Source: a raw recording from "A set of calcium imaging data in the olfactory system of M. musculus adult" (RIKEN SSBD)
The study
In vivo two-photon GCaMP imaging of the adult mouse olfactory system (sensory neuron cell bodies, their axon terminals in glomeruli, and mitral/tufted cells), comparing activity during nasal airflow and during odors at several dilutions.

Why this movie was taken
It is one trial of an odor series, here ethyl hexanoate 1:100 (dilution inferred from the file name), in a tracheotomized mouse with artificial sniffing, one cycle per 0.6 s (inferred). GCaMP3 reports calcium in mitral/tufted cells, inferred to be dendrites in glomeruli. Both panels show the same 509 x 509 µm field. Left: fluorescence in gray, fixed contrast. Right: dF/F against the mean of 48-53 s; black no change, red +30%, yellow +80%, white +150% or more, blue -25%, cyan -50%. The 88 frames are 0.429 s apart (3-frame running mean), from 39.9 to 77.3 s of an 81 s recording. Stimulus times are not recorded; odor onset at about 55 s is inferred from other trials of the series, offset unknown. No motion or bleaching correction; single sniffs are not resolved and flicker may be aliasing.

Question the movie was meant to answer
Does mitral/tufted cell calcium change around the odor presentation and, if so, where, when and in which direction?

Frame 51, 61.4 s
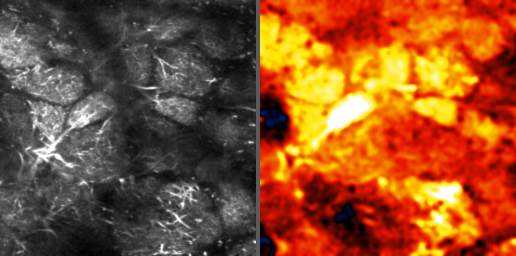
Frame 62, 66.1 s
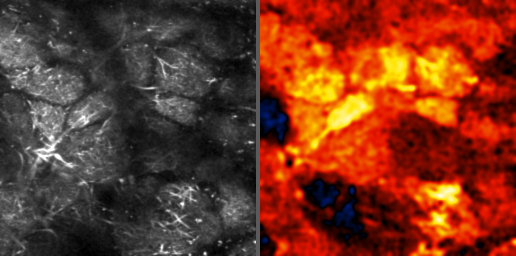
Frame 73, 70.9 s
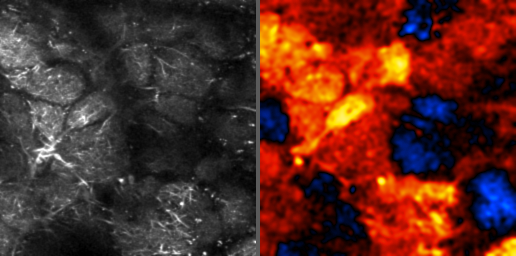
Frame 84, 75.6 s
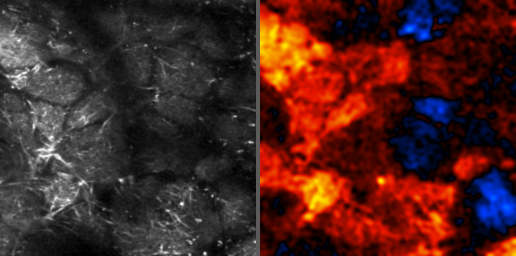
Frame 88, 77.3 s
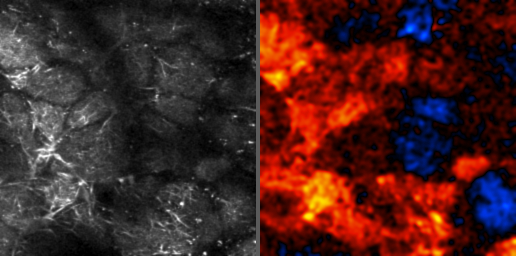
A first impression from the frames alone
Early responders recover in roughly the reverse of their shutdown order. Frames and notes: the left-edge glomerulus collapses first (about 58.0-58.8 s). The lower-left tufts and small dim glomerulus follow, and the upper-left tufts only decline slowly. After about 67-68 s the upper-left tufts rise again first (69.6-71.7 s). The lower-left tufts follow from about 71.7 s and the small dim one is clear by about 73-74 s; the left-edge glomerulus passes its reference only near 75.6 s. The notes describe each reactivation but not this ranking. Inference: if ethyl hexanoate washes out slowly, glomeruli with the most sensitive receptors would be blocked first and released last, so shutdown and recovery times would rank receptor affinity in one trial. Slow recovery after a more intense early drive would give the same order. With four glomeruli, the order could also be chance.

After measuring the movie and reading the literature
First glomeruli to fall silent wake last
In one mouse smell center filmed three times, four spots that lit up early in a strong odor went quiet and came back seconds after the odor probably ended, the quickest to go quiet returning last, but a fifth spot broke this order and the cause was not tested.

The test that would tie this to receptor affinity could not be run: there are no weaker dilutions, sensory-axon movies or odor trace among the available files. The widest rank tests also came out weak. What follows is therefore a description of a few glomeruli in one field.

Early in a strong odor, some olfactory bulb glomeruli respond briefly, go quiet while neighbors stay active, then light up again. Of 12 early-responding regions I measured, eight rebounded in three of three movies and four did so barely or not at all. Other glomeruli drop together at about 67-68.5 s, which I infer is odor offset.

For the four glomeruli the reader named, the order is reversed. Left-edge falls by half at 57.4 s, lower-left and small dim near 58 s, upper-left near 60 s. Half-recovery runs upper-left at 70 s, lower-left and small dim at 72-73 s, left-edge at about 75 s or later. All six pairs are reversed in all three movies; with other fall measures it is five or six of six. The middle two are tied, so there are only three ranks, from one animal.

The wider picture is mixed. By half times 19-20 of 21 pairs are reversed in seven regions, but that leaves out the lower-middle region after seeing that it breaks the rule. With it, 21-23 of 28 are reversed (P = 0.07). A fixed recovery threshold leaves no relation in movie 9 for all eight regions. Automatic segmentation is significant in one movie of three.

Processing is unlikely to explain the named four. Removing clipped pixels moved half-falls by at most 0.3 s. The running mean could reorder near ties but not gaps of seconds. The excerpt's end makes left-edge recovery a lower bound. Drift is below 0.6 pixel.

My best guess is that strong odor silences heavily driven sensory neurons, by depolarizing block or adaptation, until washout frees them. Inhibition within the bulb remains a serious rival and fits lower-middle better. Neither cause was tested here.

The kind of event is known. The nearest paper opened, on perceptual constancy in mice, shows fast adaptation, a dip below baseline and a delayed rebound, with longer delay for stronger odor. What may be new is the comparison of shutdown and return across glomeruli. The source paper was not accessible and may already plot it.

To decide, measure every rebounding glomerulus in several animals, with dilution thresholds, axon imaging and an odor trace.

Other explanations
1. Slow receptor adaptation without spike block: same prediction here, not separable (within the 50%). PMC4585128 finds glomerular habituation peripheral, recovering over minutes.
2. Bulb inhibition shutting M/T cells and released after offset. For: lower-middle rises at once at the presumed offset, with small amplitude (0.38-0.42), and some glomeruli fall below reference after offset. PMC11908152 explains non-monotonic sensitive glomeruli by inhibition. Against: delays of seconds that differ among the other glomeruli are not the simplest release. About 30% as main cause.
3. Chance order: only three ranks in the named four, and repeats are not independent. About 40% that no reversed order survives in more glomeruli.
4. Movie processing or imaging artefact, about 3% for the rebounds. The 3-frame mean (about 1.3 s) blurs steps and could reorder the near ties, but not the 2-5 s gaps. Fixed display contrast clips up to 24% of upper-left pixels at peak; excluding every clipped pixel changes half-falls by 0.3 s or less and leaves 6 of 6 pairs reversed. Detector offset only scales dF/F, so half times are unchanged. The excerpt ends at 77.3 s and truncates left-edge recovery, making it a lower bound; this does not create the order. Drift at most 0.55 px, no duplicates. Single-plane imaging; out-of-focus mixing is possible between the adjoining lower-left and lower-middle regions.
5. Second odor pulse or flow change near 67 s: stimulus times unrecorded; about 8%.

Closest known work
Nearest: PMC11633753 (opened). Same: mouse M/T glomerular calcium, strong odor, fast fall below baseline, delayed rebound after odor end, longer delay for stronger odor. Differs: the passages read follow one primary glomerulus over concentrations. Left as new: a comparison of shutdown and return order among several glomeruli in one trial, shown here for four in one field and not generalizing cleanly; the paper was read in passages, not in full.
PMC11908152 (opened): sensitive M/T glomeruli are more non-monotonic with concentration, explained by inhibition; no return order in passages read.
PMC4585128 (opened): peripheral habituation over minutes; no return order.
PMC9925048 (opened): locust receptor neurons with offset motifs growing over repeated pulses; different animal and no glomerular ranking.
PMC9757753 (could not open): known only from its title.

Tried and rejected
Clipping of the brightest pixels as the source of the late upper-left half-fall: tested, shift at most 0.3 s. Drift and duplicate frames: too small or absent. Pixel-wise fall-recovery correlation: only -0.13 to -0.35, dominated by region size and lower-middle. Automatic segmentation: negative in 3 of 3 movies, significant in 1. Fixed recovery threshold: supports the order in the named four, but not in eight regions in movie 9 (rho 0.00); it is sensitive to rebound amplitude and to a small early rise in the second lower-left region. Rise time as predictor: none, with coarse sampling. One search refused at the limit.

